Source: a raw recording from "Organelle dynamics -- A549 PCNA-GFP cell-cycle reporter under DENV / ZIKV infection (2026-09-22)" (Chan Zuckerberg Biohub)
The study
A549 human lung adenocarcinoma cells (ATCC CCL-185), endogenously tagged with PCNA-GFP and seeded at 70,000 per well, were filmed live on the mantis label-free and light-sheet microscope. Wells were uninfected (C2) or infected at MOI 5 with Dengue (C3) or Zika virus (C4), 28 fields each.

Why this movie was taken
It is one field of the uninfected control, well C2, collected for comparison with the infected wells; it was not chosen for what it shows. Left: fluorescence, white = PCNA, a reporter of DNA replication foci in S phase. Right: label-free phase of the same field, one plane. 91 frames, 30 min apart, from 3 h to 48 h after the other wells were infected; 0.227 µm per pixel. The fluorescence is a projection that may not span the cells' whole depth, reduced in size and shown with gamma 0.55 at fixed contrast; the brightest parts can saturate. Bleaching, drift and focus are uncorrected. No channel reports infection, and the virtual stains are not shown. Fields of one well may overlap, so they are not independent replicates.

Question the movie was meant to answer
How do the PCNA signal, nuclei and cell shape behave over time in uninfected cells, as a baseline for the infected wells?

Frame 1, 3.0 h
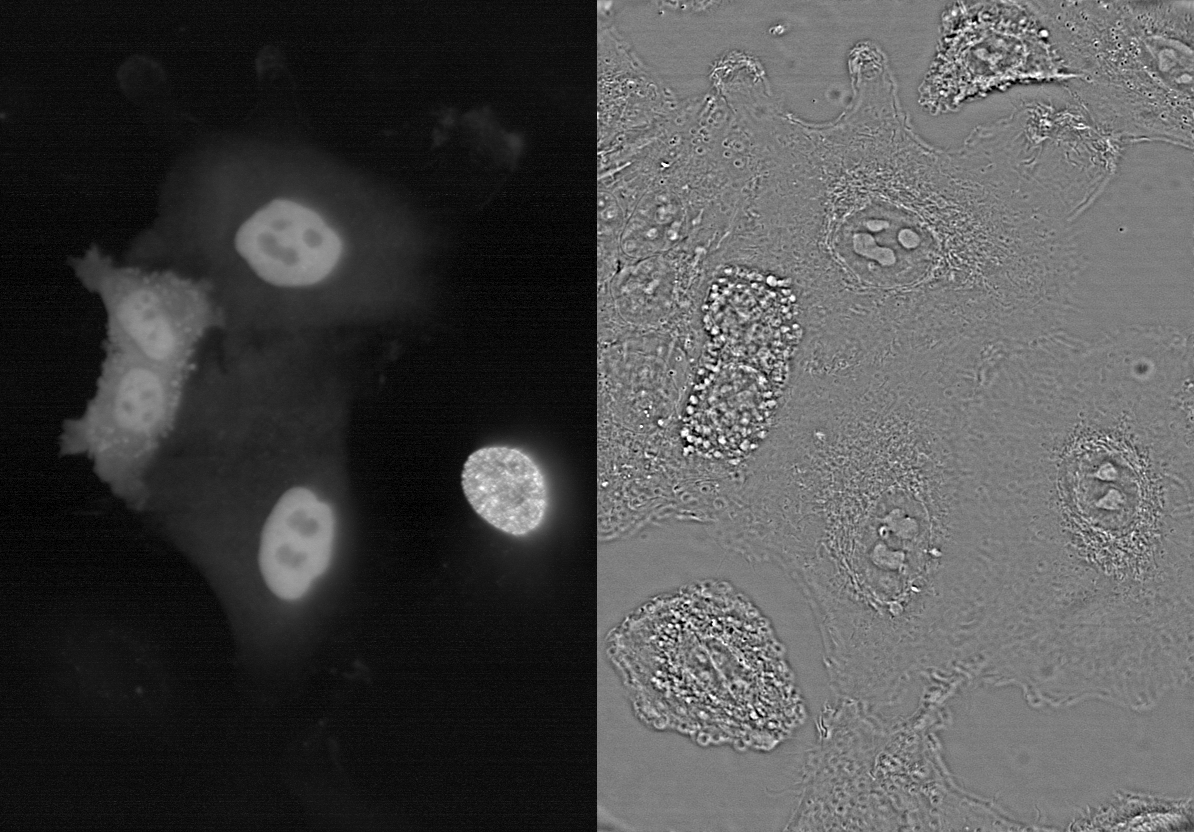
These A549 lung carcinoma cells carry GFP on their own PCNA, the ring-shaped clamp that slides along DNA and holds polymerases at the replication fork. In other cells, PCNA is spread through the nucleoplasm in G1 and G2, gathers into foci during S phase, and floods the cell when the nuclear envelope breaks down at mitosis. This uninfected well asks how that cycle, along with nuclear and cell shape, runs without virus.

The population is unsynchronised. One nucleus is replicating its DNA: PCNA is loaded into many fine foci across its interior and already lines the nuclear rim in places, which suggests mid S phase. Two large, flat, well-spread cells hold PCNA evenly in the nucleoplasm and exclude it from nucleoli, which phase shows as dense bodies at matching places. They are outside S phase, but one frame cannot separate G1 from G2. Beside them, two small nuclei lie in a compact, rough-surfaced pair with substantial cytoplasmic PCNA. They are probably daughters of a recent division, already with nucleoli and re-importing PCNA, though a binucleate or stressed cell is possible.

Several cells seen in phase show little or no PCNA signal, either because they lack the tag or because they express little PCNA, so fluorescence reports only part of this population.

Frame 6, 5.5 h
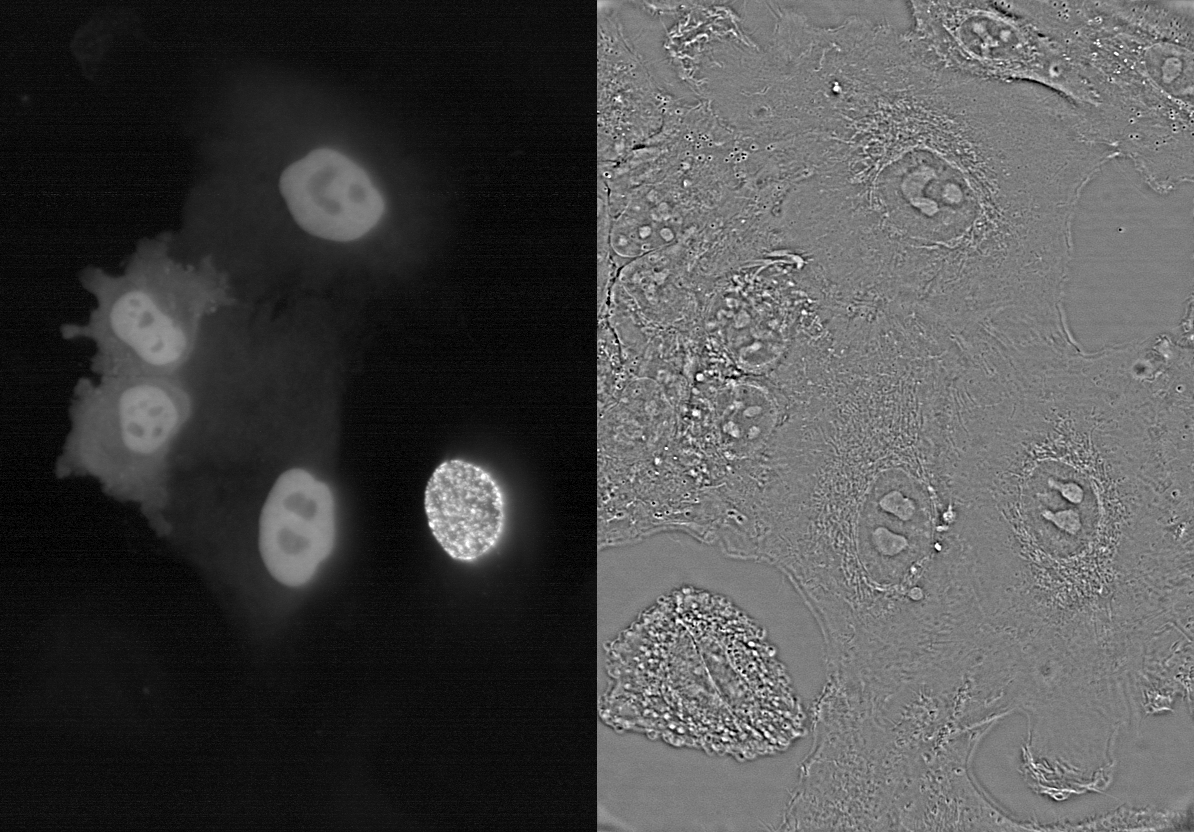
The replicating cell is moving deeper into S phase. Its PCNA foci become sharper and more crowded along the nuclear rim, and a large internal cluster brightens at about 4 to 4.5 h, then breaks up by 5.5 h. Clamps are probably unloading where stretches of DNA are finished and loading at later-firing origins, with peripheral and perhaps perinucleolar chromatin now being copied. That fits a move from mid toward late S, although the cluster's site is uncertain in a projection.

The compact pair is spreading: its rough surface flattens, thin ruffling margins extend, and the two nuclei and their nucleoli become distinct. A deepening cleft between the bodies supports recent daughters over a binucleate cell. Their cytoplasmic PCNA fades relative to the nuclei, consistent with continued import but also with thinner cytoplasm.

Both large cells stay free of foci. The upper one withdraws its projections and its nucleus migrates away from the pair, while the lower nucleus barely moves, so this is cell movement rather than stage drift.

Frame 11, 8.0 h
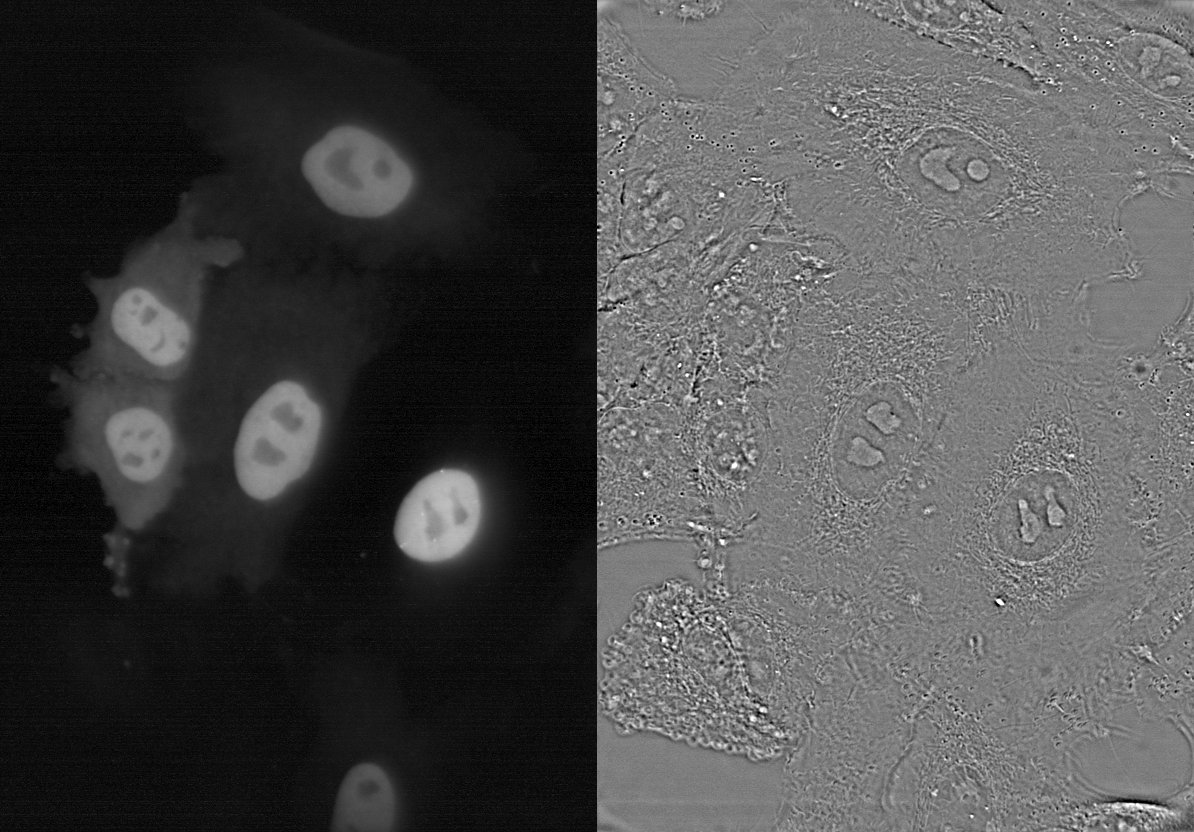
The replicating cell finishes S phase and enters G2, the clearest cell-cycle step so far. Its fine PCNA foci coarsen at 6 to 6.5 h, then by 7 h thin out to fewer large bright foci, many along the nuclear rim, the usual late-S pattern of heterochromatin replication. By 7.5 h only a few small puncta remain. As the last forks finish, clamps are unloaded into the nucleoplasm, so PCNA becomes bright and even and the nucleoli stand out as exclusions. This switch from coarse foci to nearly even PCNA takes no more than 30 min, a sharp marker for the end of S phase.

The pair now shows a clear boundary between two bodies, strengthening the case for daughters, probably in G1 since neither forms foci. They extend and retract processes separately. The lower large cell's nucleus now migrates up alongside them, and another PCNA-positive cell without foci moves in from below.

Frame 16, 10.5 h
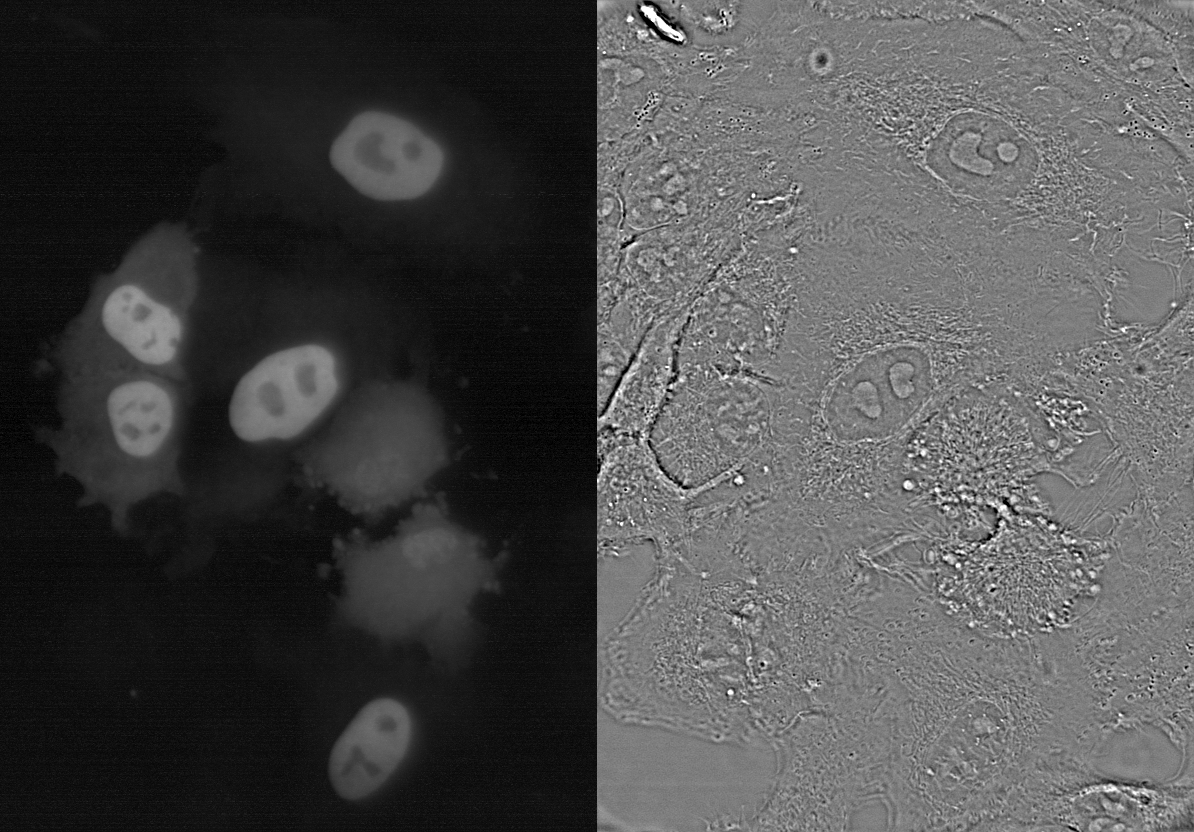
The former replicating cell completes G2 and divides. Its last PCNA puncta fade between 8.0 and 9.0 h. At 9.5 h the nucleus is still intact, with PCNA excluded from more rounded nucleoli.

By 10.0 h the nuclear envelope has broken down: PCNA fills a rounded cell except for a straight, darker bar, the condensed chromosomes at the metaphase plate. PCNA looks dimmer mainly because it is diluted through the cytoplasm, not necessarily destroyed. Retraction fibres hold the old footprint. By 10.5 h two rough, blebbing daughters lie on either side of the former plate; a faint nuclear signal, clearest in the lower one, suggests PCNA re-import has begun. Abscission cannot be judged. G2 lasted about 2 to 2.5 h counted from when PCNA became nearly even at 7.5 h, close to the 2.6 h measured in HeLa cells (PMC11311332).

These daughters resemble the compact pair at 3 h, strengthening that interpretation; the pair remains free of foci. The adjacent large cell's nucleus turns as the daughters spread, perhaps pushed by them.

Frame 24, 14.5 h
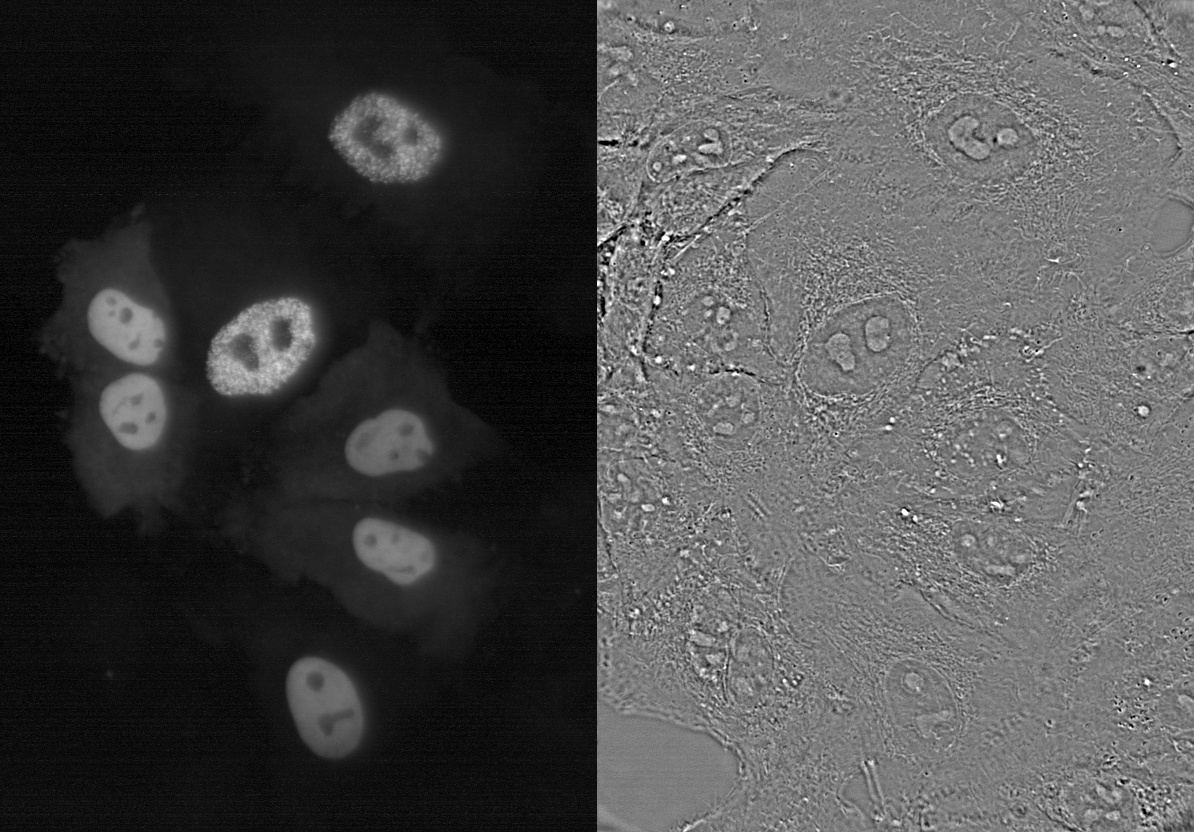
Both large, flat cells enter S phase, which settles the ambiguity left at 3 h: they were in G1, not G2. The central nucleus holds PCNA evenly at 12.0 h and is packed with foci by 12.5 h; the upper one is still almost even at 13.0 h and full of foci by 13.5 h. Such a fast switch suggests existing clamps are being loaded onto DNA as many early origins fire, rather than PCNA building up slowly. Nucleoli remain clear of foci. In the central nucleus the foci become finer and more even by 14.5 h, probably as forks spread through more early-replicating chromatin. The two starts, about 1 h apart, could reflect sister cells or coincidence.

The new daughters rebuild interphase: nuclear PCNA rises from 11.0 h, nucleoli are distinct by 12.0 h, and the blebbing bodies flatten into spread cells with a clear boundary. They lie between the central and lowest cells, while the compact pair stays on the far side of the central cell.

The compact pair still lacks foci after 11.5 h, consistent with a long G1. The lowest PCNA-positive cell also lacks foci, its phase unresolved.

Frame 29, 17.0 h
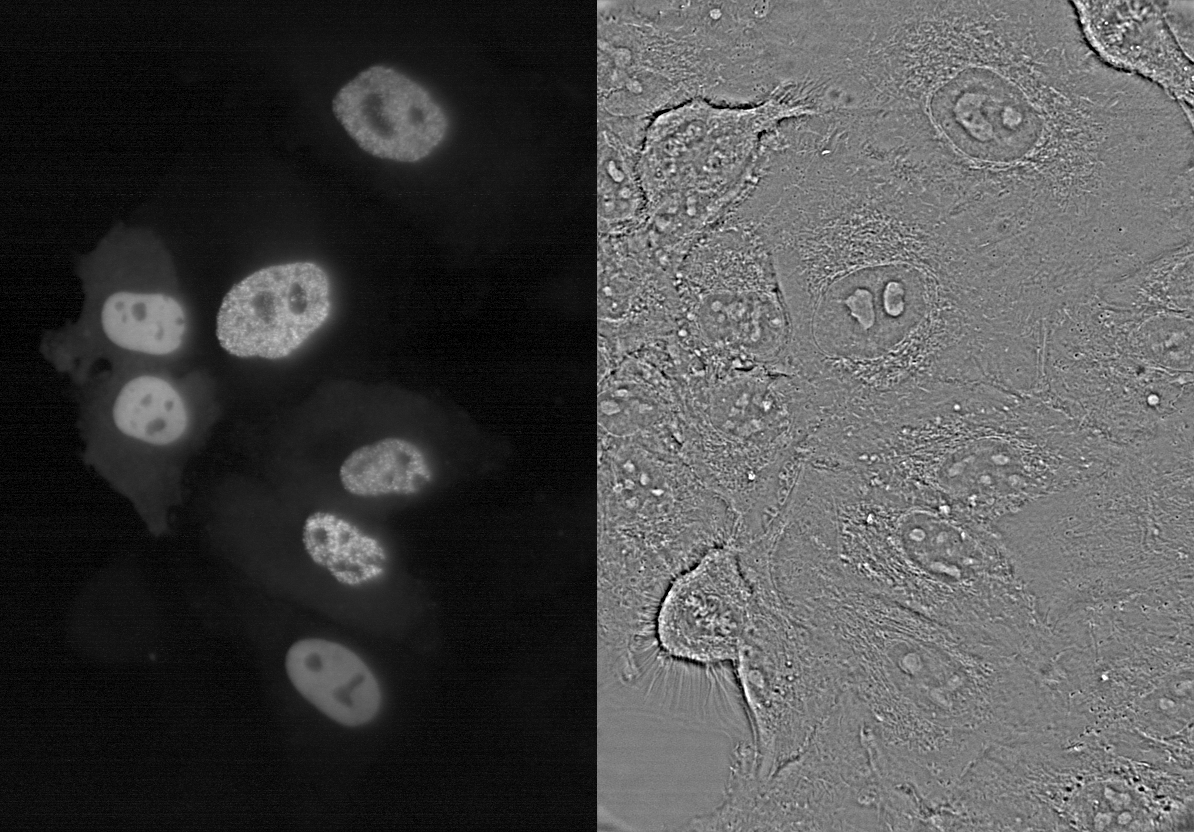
The two sisters born at 10.5 h now start replicating their DNA, about an hour apart. They lie between the central and lowest cells, and both nuclei are even until 15.5 h. The lower sister fills with foci at 16.0 h; the upper is still almost even at 16.5 h and has foci by 17.0 h. Their G1 therefore lasted only about 5.5 to 6.5 h, and so small a lag suggests inherited, shared timing of S entry. The compact pair makes the contrast: on the other side of the central cell, both of its nuclei remain even after at least 14 h of G1.

The two large cells remain in S phase, their foci finer and less contrasted, as expected of widespread early replication. The lowest cell forms no foci.

PCNA-poor cells cycle too. By 17.0 h one beside the open gap has pulled in, leaving splayed retraction fibres; its nuclear outline has gone, condensed chromosomes form an irregular band, and a faint PCNA signal fills the cell, so it is entering mitosis. A second, above the compact pair, has also contracted and lost its nuclear outline.

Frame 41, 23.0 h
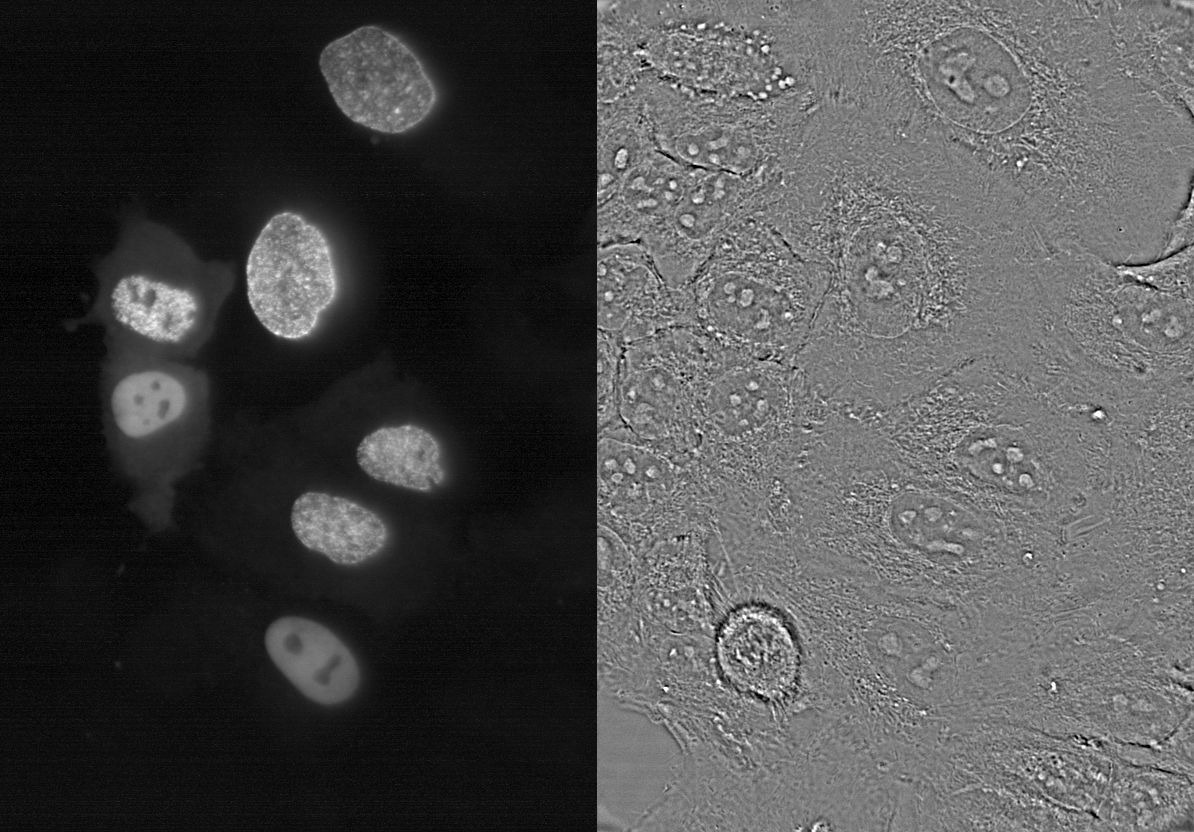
One sister of the compact pair now starts S phase. Its nucleus, the upper one, holds PCNA evenly through 20.5 h, is mottled at 21.0 h and is packed with foci by 21.5 h, so its G1 lasted at least 18 h, about three times that of the pair born at 10.5 h. Its sister still has no foci at 23.0 h. This lag of about 2 h or more weakens the idea that sisters always share a tightly set S-entry time.

The two large cells progress toward mid S phase: PCNA builds along the nuclear rim by 22.0 to 23.0 h, clearest in the central nucleus, as later-firing peripheral chromatin is probably copied. After 9 to 10 h they are still replicating. The foci of the pair born at 10.5 h become finer and more even.

The lowest cell has lacked foci since about 8 h, favouring a long G1 or quiescence, although G2 arrest remains possible.

The two PCNA-poor cells in mitosis at 17.0 h divide. The one by the gap is a sphere at 17.5 h and two bodies joined at a tight seam by 18.0 h, which re-spread by 19.0 h; the other has two separated chromosome masses at 17.5 h, indicating anaphase. At 23.0 h another nearby rounds up, probably for mitosis.

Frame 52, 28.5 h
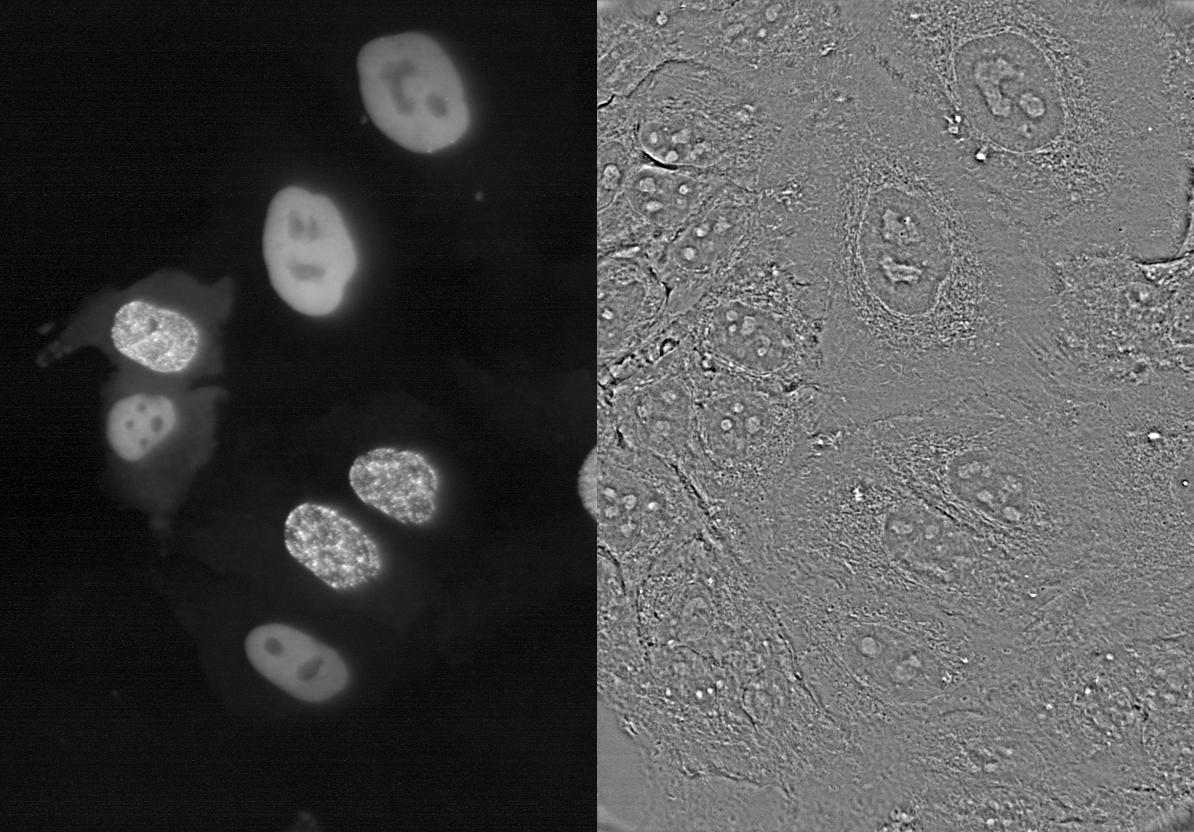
Both large cells finish copying their DNA and enter G2, still about an hour apart. In the central nucleus, PCNA shifts from a bright rim and fine foci to coarse, intense foci at 26.0 to 26.5 h, with dark nucleoplasm between them. By 27.0 h it is even apart from scattered puncta, so clamps concentrated on late-replicating heterochromatin are unloaded within 30 min. The upper nucleus repeats this, with coarse foci at 27.5 h and few puncta by 28.0 h. S phase therefore took about 14.5 h in each, twice the 7 h measured in HeLa cells (PMC11311332), perhaps because of large genomes or imaging stress.

The foci of the pair born at 10.5 h coarsen together, suggesting mid to late S. The replicating sister of the compact pair gains a bright nuclear rim by 28.5 h, while the other still lacks foci at least 25 h after birth, widening their lag to at least 7 h.

The PCNA-poor cell that rounded at 23.0 h is replaced by two elongated bodies by 23.5 h, supporting division. The lowest cell is unchanged.

